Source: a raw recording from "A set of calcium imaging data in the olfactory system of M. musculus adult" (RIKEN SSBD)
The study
In vivo two-photon GCaMP imaging of sensory neuron cell bodies, their axon terminals in olfactory bulb glomeruli, and mitral/tufted (M/T) cells, comparing activity during nasal airflow and during odors at several dilutions. Narrow strips were scanned at about 28 Hz to follow single sniff cycles.

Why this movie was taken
It is one odor trial of many. A tracheotomized living mouse receives artificial sniffing, one cycle per 0.6 s (inferred), and acetophenone 1:100 (inferred from the file label) for 12 s. The indicator is GCaMP3 in M/T cells, inferred to be dendrites in glomeruli. Stimulus times are not recorded; onset near 55 s, hence an end near 67 s, is only inferred from other trials in the series. Both panels show the same 465 x 24 µm strip. Top: gray fluorescence, fixed contrast, lightly smoothed. Bottom: dF/F against the mean of 48-53 s, blurred; black no change, red +30%, yellow +80%, white +150% or more, blue -25%, cyan -50%. The 259 frames, 0.108 s apart, each average 3 scans and cover 48.0-75.9 s of an 81 s recording. There is no motion or bleaching correction, so tissue shifts can mimic signal changes.

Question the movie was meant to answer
Does fluorescence in this strip change around the odor period, and if so where, when, in which direction, and with any relation to the sniff cycle?

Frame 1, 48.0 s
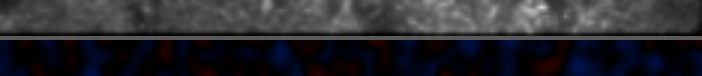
The strip most likely crosses several glomeruli of the olfactory bulb, where the apical dendritic tufts of mitral and tufted (M/T) cells receive input from sensory neuron axons. In the mouse, each glomerulus pools axons from neurons expressing one odorant receptor. Their glutamate depolarizes the tufts, calcium enters through glutamate receptors and voltage-gated channels, and GCaMP3 brightens. Local interneurons restrain both the axon terminals and the tufts, so an odor can raise calcium in some glomeruli and lower it in others. Airflow itself can also drive sensory neurons, partly through their mechanical sensitivity, so artificial sniffing every 0.6 s may impose a rhythm before any odor arrives. Acetophenone will test which tufts add an odor response to that background, and whether it follows the sniffs.

At present the M/T dendrites appear to be at baseline. Their resting fluorescence forms a grainy, unevenly bright neuropil, broken by darker gaps that are probably glomerular borders, cell bodies without indicator or blood vessels. Relative to the 48–53 s reference, the dendrites show only faint, scattered deviations of both signs, with no whole glomerulus active. Noise or slight tissue movement could produce this pattern, and one frame cannot reveal sniff coupling.

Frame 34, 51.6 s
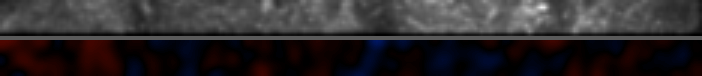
The M/T dendrites are still at baseline, but one glomerulus is already pulsing with the airflow. Tufts in the brighter neuropil beyond the central dark gap rise and fall by about 4-6% in a regular rhythm, peaking near 48.1, 48.8, 49.4, 49.9, 50.5 and 51.1 s. That is one pulse per inferred 0.6 s sniff. The leftmost tufts carry a much fainter ripple out of step with it: near 49.7 s they sit about 6% up while the pulsing tufts dip 4%, and within 0.2 s the contrast reverses.

Even without odor, moving air drives sensory neurons, partly through their mechanical sensitivity (PMC7378796), so the tufts probably relay each artificial inhalation. The rhythm stops at the dark gaps on both sides, which supports reading them as glomerular borders and suggests that one receptor's axons are far more airflow-sensitive than their neighbours'. Tissue pulsation fits poorly, because adjacent compartments and the dendritic texture do not move with it. At 51.6 s these tufts are between a trough and the next rise, and no glomerulus shows a sustained response.

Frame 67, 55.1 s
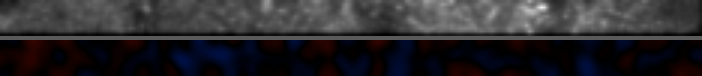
The M/T tufts are still at baseline, with no odor response yet, while the glomerulus beyond the central gap keeps its airflow rhythm. Its tufts peak about 6% above reference near 53.5 s, fall about 5% below it near 53.9 s, peak again near 54.2 s and are back below reference by 54.5 s. The cycle stays near 0.6 s, so these swings are most likely successive artificial inhalations rather than isolated events. Tufts before the central gap stay within about 2-4% of reference without a clear rhythm, so the pulses respect the gap as a glomerular border. A whole-field focus shift would not be so confined.

The tufts are a faint mixture of small rises and dips at 55.1 s, close to the inferred odor onset. That silence says little about acetophenone sensitivity: odor must still be inhaled, dissolve in mucus and activate sensory neurons before their glutamate can raise tuft calcium, and GCaMP3 adds its own lag.

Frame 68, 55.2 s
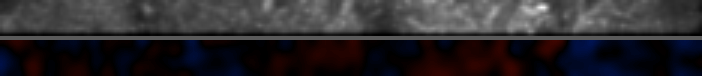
The M/T tufts show no clear odor response yet. Over this single 0.1 s step, tufts beyond the central dark gap and those just before it edge about 2% above reference, while those past the next dark gap, toward the far end, dip by about 4-5%. Both changes are within or barely beyond the earlier baseline flicker, so I would not call either an event.

The small rise beyond the central gap comes about three 0.6 s cycles after that glomerulus peaked near 53.5 s, so it is probably the next airflow pulse rather than the start of an odor response. The far-end dip has the opposite sign across a likely glomerular border, as expected if neighbouring glomeruli received different sensory drive or local inhibition, though noise alone could produce it. If acetophenone is beginning to drive these tufts, a rise should outgrow the airflow rhythm and persist over the next few inferred sniffs.

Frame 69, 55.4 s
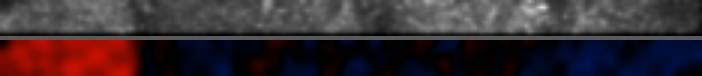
The M/T tufts in the leftmost compartment have switched on together: within about 0.1 s their GCaMP3 signal rises by nearly a fifth almost throughout, and the resting image brightens too. The rise stops sharply at the first dark gap, so a tissue shift is an unlikely cause. The active stretch spans about 90 µm, a plausible width for one mouse glomerulus, which supports this gap as a glomerular border.

Such speed and uniformity suggest a synchronous volley from converging sensory axons, probably spread among the tufts by their electrical coupling and shared glutamate. Arriving near the inferred onset and far exceeding both flicker and airflow ripple, it is probably the first inhaled acetophenone, although one frame cannot show persistence or sniff locking.

The weak rise around the central gap at 55.2 s has faded, as an airflow pulse should. Tufts at the far end remain about 4-5% below reference, still too weakly to call inhibition.

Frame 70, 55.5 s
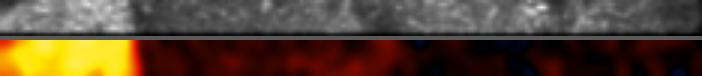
The leftmost glomerulus is now responding strongly: in about 0.1 s its M/T tufts climb from nearly a fifth above reference to about 85%, and their resting texture brightens in place. The response has now grown across two successive frames, well beyond the baseline flicker. Calcium is probably still entering as sensory axons keep releasing glutamate and the tufts fire a burst, although GCaMP3's slow binding could also stretch a briefer influx over these frames. The rise still ends sharply at the first dark gap, as expected if one receptor's axons drive this glomerulus. Only its outer corner lags, perhaps where the tuft thins at the glomerular edge.

Tufts between that gap and the central one turn positive together, by about 6-10%. This is slightly more than they showed at any moment of the baseline and covers the whole compartment, so it may be the leading edge of a second, later response. The rise is not strongest beside the active glomerulus, so simple light spillover fits poorly. The far-end dip has largely vanished, which weakens any reading of it as inhibition.

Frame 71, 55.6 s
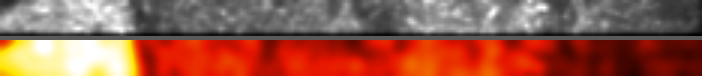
M/T tufts across most of the strip have now joined the response, about 0.2 s after the leftmost glomerulus. Between the first dark gap and the one near the far end, they jump to roughly 25-40% above reference in one step, and their texture brightens in place. The leftmost tufts keep climbing, reaching or approaching 150% in places.

This staggered recruitment may reflect receptor affinity: sensory neurons most sensitive to acetophenone fire first, and less sensitive ones reach threshold later in the same inhalation. In mice more receptors are recruited as acetophenone concentration rises (PMC7189481), and in other recordings odor onset latency depends mainly on the glomerulus, spread over about 150 ms (PMC6397951). Slower polysynaptic excitation could also contribute. Scattered light from the leftmost glomerulus fits poorly, because the strongest new rise lies beyond the central gap, in tufts that were silent 0.1 s earlier. That gap rises too, perhaps from out-of-focus dendrites.

Far-end tufts rise only by about 10-14%, suggesting less drive or more inhibition at this stage.

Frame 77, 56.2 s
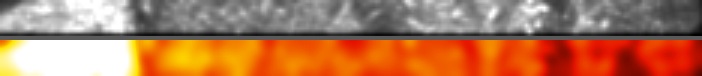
The M/T tufts now respond in pulses, with different glomeruli out of step. Leftmost tufts reach about 140% at 55.7 s, sag to about 110% by 55.9 s, then surge at 56.1 s to the 150% display ceiling. That is about 0.65 s after their first rise, close to one inferred sniff, so a second inhalation is probably renewing sensory glutamate release before calcium has cleared. Two rises fit sniff locking but do not prove it. Far-end tufts keep the same beat at lower strength: they rise to about 20%, fade near 55.9 s, then reach about 25%. This is weak excitation, not inhibition.

Tufts on both sides of the central gap instead peak at about 65-95% near 55.9 s, just as the leftmost ones sag. By 56.2 s those beyond the gap have fallen to about half their peak and those before it to about 65-75%, while the leftmost glomerulus climbs. Opposite directions argue against a shared focus shift. The delay probably reflects later recruitment within each sniff, and the fall calcium clearance, perhaps hastened by inhibition.

A weaker seam before the central gap separates stronger from weaker tufts, suggesting another glomerular border.

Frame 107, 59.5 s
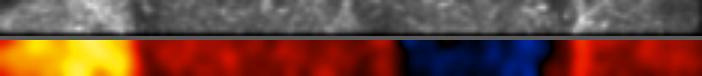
The M/T tufts now follow the artificial sniffs, each glomerulus in its own way. The leftmost tufts pulse every 0.6 s, peaking at 56.2, 56.8, 57.4, 57.9, 58.6 and 59.1 s, and each pulse swings by roughly 30-50 percentage points around a level falling from about 140% to 95%. Far-end tufts pulse almost in step and build up until about 58 s before easing; a bright branched process there, probably a dendrite, peaks near 65%. Tufts between the first and central gaps pulse about 0.25 s later, as at their first rise, while decaying to about 15%. Each inhalation therefore seems to renew glutamate release, while sensory adaptation or inhibition trims the response.

Just beyond the central gap, tufts fall through baseline near 57.4 s and settle about 8-9% below it by 59 s. Their texture dims in place while both neighbours stay elevated, so a focus shift is unlikely. Calcium clearance alone would stop at baseline. The undershoot implies that activity present before odor, such as the airflow pulses, is now reduced. GABAergic inhibition of tufts or terminals could do this, but in other mouse recordings M/T suppression nearly always came with reduced glutamate input (PMC8059884). The suppressed stretch spans about 95 µm, plausibly one glomerulus.

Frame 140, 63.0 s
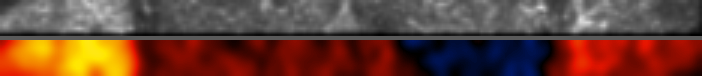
The glomeruli have settled into a sustained, sniff-driven pattern, which suggests that acetophenone is still being inhaled. The leftmost M/T tufts swing by about 45 percentage points with every 0.6 s cycle, from peaks of 118% falling to 94% down to troughs of 70% falling to about 50%. Their average thus declines slowly, from about 95% to 73%: each inhalation probably renews sensory glutamate release, while adaptation or inhibition weakens the next.

Far-end tufts pulse in step with them, between about 11% and 26%, and the branched process there between about 17% and 49%, so both glomeruli share a sniff-linked drive. Tufts between the first and central gaps, now only about 12% up, keep a faint ripple about 0.25 s later, nearly in antiphase. Their sensory neurons or circuits may simply respond later in each sniff.

The glomerulus beyond the central gap stays about 8% below reference, and its airflow ripple has shrunk to less than half its pre-odor size. The suppression has lasted over 5 s, making an afterhyperpolarization from the first burst less likely than ongoing inhibition or reduced airflow-driven input.

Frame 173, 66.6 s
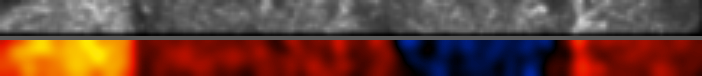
The M/T tufts hold most of their sustained pattern, still pulsing with each inferred sniff, so acetophenone is probably still driving them close to its inferred end. The leftmost tufts peak near 77-89% and fall to about 41-52% between pulses, and their average now declines only slightly, near 65-70%. Adaptation has nearly levelled off there.

The far-end tufts stay in step with them but weaken: their peaks ease from about 24% at 63.5-64.1 s to about 18% by 66.5 s, and those of the bright branched process from about 48% to 32%. Sensory adaptation or growing inhibition could explain the loss. Because the two glomeruli still share the beat yet weaken at different rates, a common inhalation drive and local adaptation can coexist.

Beyond the central gap, the tufts remain about 7% below reference, now for nearly 9 s, which favours ongoing inhibition or reduced airflow-driven input over a brief afterhyperpolarization. Tufts between the first and central gaps stay near 12%, with their later ripple.

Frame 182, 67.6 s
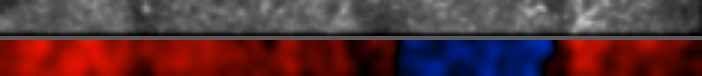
The leftmost M/T tufts are losing their sustained response, probably because acetophenone delivery has ended. After a sniff trough near 48% at 66.8 s and a pulse to about 84% at 67.0 s, they fall to about 28% by 67.5 s and 21% by 67.6 s, lower than any trough during the odor. The 67.0 s pulse is the twentieth since onset, just the number expected from 12 s of odor at one sniff per 0.6 s. The next rise was due about now, but none appears. Sensory glutamate release has therefore probably dropped, leaving calcium clearance and GCaMP3 unbinding to set the decay. Neighbouring texture holds its place, so a focus shift is unlikely.

The far-end branched process shares this last pulse, reaching about 34%, then drops to about 20% by 67.4-67.6 s.

The other glomeruli have not followed. Tufts between the first and central gaps ripple around 10-20%, and those beyond the central gap remain about 8-10% below reference. Lingering odor, slow sensory shutdown or persistent inhibition could outlast the strong excitation.

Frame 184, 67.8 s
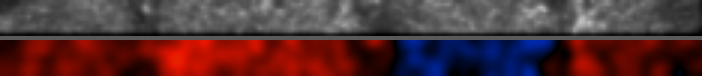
The leftmost M/T tufts keep shutting down: their GCaMP3 signal nearly halves again in about 0.2 s, to roughly 12% above reference. The fall has now run well past the point where another sniff-driven rise was due, strengthening the idea that acetophenone drive has ended and calcium is being cleared with little renewed influx.

Tufts between the first and central gaps do the opposite, brightening over two successive frames from about 15% to 20%, and to about 25% just beyond the first gap. These opposite changes across a border, with texture in place, argue against a focus shift. The step is small, and it comes about 0.8 s after the last leftmost pulse, when the delayed ripple of these tufts would next peak. It may therefore be another airflow pulse, perhaps on a rising baseline. Disinhibition is another guess: as the leftmost glomerulus falls silent, interneurons it drives may release their neighbours.

Beyond the central gap, tufts remain about 9% below reference, so any release from inhibition has not clearly reached them. Far-end tufts weaken slightly, within flicker.

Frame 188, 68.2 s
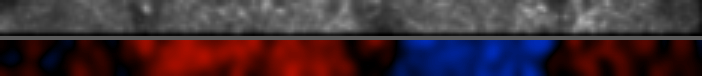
The leftmost M/T tufts have essentially returned to baseline. From roughly 12% above reference they fade over about 0.4 s to 2%, with scattered dips no larger than the earlier flicker. Nearly two inferred sniffs have passed since the 67.0 s pulse without a new rise. The decay since then has a time constant of about 0.4 s, so sensory drive has probably ended and calcium has largely cleared.

The far-end tufts now follow, including the bright branched process, which falls from about 17% to 8%; its drive probably stopped too.

Tufts between the first and central gaps hold near 20% until 68.0 s, easing to about 15% at the last frame. They rise and ease much as one sniff pulse would, but stay above their level during the odor; the cause stays open. Beyond the central gap, suppression becomes more uniform and slightly deeper, from about 8% to 12% below reference, which weakens my guess of general disinhibition. If inhibition maintains it, activity in the leftmost tufts is not needed moment to moment; the still-active neighbouring glomerulus or slow GABA signalling could sustain it.

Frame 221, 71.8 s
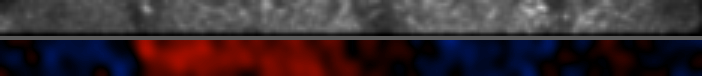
The M/T tufts now recover at different rates, and the leftmost glomerulus overshoots into mild suppression. From about 69 s its tufts sit steadily 4-5% below reference. Lingering inhibition, an afterhyperpolarization or adapted sensory neurons that answer airflow less well could cause this, although focus drift could mimic so small a dip.

Tufts between the first and central gaps stay active at roughly 10-20%, strongest near 70-70.7 s on the side facing the first gap. Their activity outlasts the leftmost response by over 3 s. Lingering odor fits this poorly unless their receptor releases acetophenone slowly, since the earliest responder is silent. Persistent M/T excitation or release from inhibition are alternatives.

Beyond the central gap, suppression eases from about 12% to 1-2% below reference when averaged over a sniff, slightly sooner beside that gap. From about 70 s the airflow rhythm also returns there, with pulses near 70.3, 70.9 and 71.6 s. The return of input together with baseline suggests that the odor had cut airflow-driven activity. Because the neighbouring glomerulus remains active, my suggestion that its activity sustains this suppression weakens. Far-end tufts rise briefly near 70.2 s, then return close to baseline.

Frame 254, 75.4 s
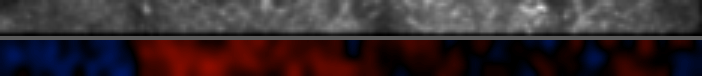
The M/T tufts are still recovering from the odor, each glomerulus on its own course. Those between the first and central gaps ease from about 12-16% above reference to roughly 7-10% by 73 s, then hold there. Some 8 s after the leftmost response collapsed, they have not reached baseline, so slow calcium clearance is an unlikely cause. Persistent M/T excitation or altered airflow-driven input is more plausible, though a slow local focus drift cannot be excluded.

Beyond the central gap, suppression ends: averaged over a sniff, the tufts cross reference near 72.6 s and reach about 4% above it by 75 s. On this rise they keep pulsing every 0.6 s, at about 72.1, 72.7, 73.3, 74.0, 74.6 and 75.1 s, with swings almost as large as before odor. The brief dip at 74.8 s is one trough of that rhythm. Airflow-driven input has therefore probably recovered. Because the neighbouring tufts stay active throughout, their activity alone does not maintain the suppression.

The leftmost tufts remain about 5% low, now for 6 s. Uniform bleaching fits poorly, since other glomeruli are at or above reference; lingering inhibition or adapted sensory neurons remain possible. Far-end tufts rise weakly near 73.5-74.2 s, within flicker.

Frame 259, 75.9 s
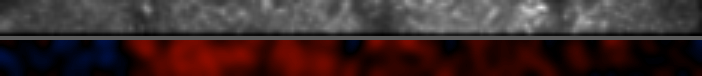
The M/T tufts beyond the central gap, suppressed for most of the odor, pulse again with the airflow and now ride above reference. From about 1% at 75.5 s they reach about 9% by 75.7-75.8 s, and more than 15% in places at the bright dendrites near their far border, then fade to about 5% by 75.9 s. This pulse follows the previous one, near 75.1 s, by about one inferred sniff and continues the rhythm that returned near 70 s, so it is probably airflow-driven input rather than a chance flicker. The leftmost tufts stay low meanwhile, so a change shared by the whole field is unlikely. Suppression has worn off there, and its mean level may even exceed baseline slightly.

Tufts between the first and central gaps hold at about 7-12%, so they end the movie without reaching baseline. The leftmost tufts remain about 2-6% low, easing slightly at the last frame. Glomerulus-specific excitation and suppression around the inferred odor period are therefore well supported, and so is a 0.6 s rhythm matching the inferred sniff, although no sniff record confirms it.

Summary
Mitral/tufted (M/T) dendrites collect sensory glutamate within glomeruli, while local interneurons restrain both terminals and tufts. Their GCaMP3 signal therefore reports excitation and, less directly, suppression.

From 48.0 to 55.2 s the tufts stayed near baseline, but those beyond the central gap already pulsed by about 4% every 0.6 s, probably with the airflow. At 55.4 s the leftmost glomerulus switched on as a unit, reaching the 150% display ceiling by 56.1 s. Most of the strip joined at 55.6 s, probably through less sensitive inputs or slower circuits. The leftmost and far-end tufts then pulsed together at every inferred sniff; the leftmost average fell from about 140% to 65%, and the far-end average from 28% to 13%. Tufts between the first and central gaps decayed to about 12%, pulsing about 0.25 s later. Tufts beyond the central gap crossed baseline near 57.4 s and settled about 8% below it by 59 s, their airflow ripple more than halved.

After the twentieth pulse, at 67.0 s, the leftmost response collapsed, reaching baseline by 68.2 s and then about 5% below it. The far end followed. Tufts between the first and central gaps brightened slightly near 67.8 s and remained about 7-12% up at 75.9 s. The suppressed tufts regained their rhythm from about 70 s and their baseline by about 73 s.

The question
The movie answers it largely. Fluorescence changes around the inferred odor period, differently by compartment: the leftmost tufts rise from 55.4 s, most others from 55.6 s, and the tufts beyond the central gap turn negative after 57.4 s. A 0.6 s rhythm runs through the strip. During odor it swings the leftmost tufts by about 40-50 percentage points, and its twenty pulses match 12 s at one sniff per 0.6 s. Outside odor it is clear mainly beyond the central gap. Sharp borders, stable texture and opposite phases make movement an unlikely cause.

Three repeat trials of the same strip show the same compartments, signs, delays and twenty pulses. There is still no odor-free control and no record of odor or sniff times, so attribution to acetophenone and inhalation rests on timing and period.

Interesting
First, the glomerulus that follows airflow most strongly is the one that odor suppresses, after about two seconds of excitation. Its rhythm shrinks and its level drops together, then both return. Local inhibition could do this, but so could reduced sensory input; in other mouse recordings M/T suppression nearly always came with reduced glutamate (PMC8059884). I am confident of the sequence, less so of its cause. Imaging sensory terminals or glutamate in the same glomerulus, with local GABA receptor blockade, would separate the two.

Second, tufts between the first and central gaps stay active for at least 8 s after the leftmost glomerulus shuts down. Their brightening at that moment is only about 5 percentage points, but repeats also show raised activity after odor. This could be disinhibition, persistent M/T activity or lingering input. Measured odor concentration, then silencing the leftmost glomerulus, would help.

Third, the leftmost glomerulus leads tufts between the first and central gaps by about 0.2 s at onset and by about 0.25 s in later sniffs, perhaps reflecting receptor sensitivity. The lag is clear and repeats across trials. A dilution series with recorded sniff phase should shift it if sensitivity sets the delay.

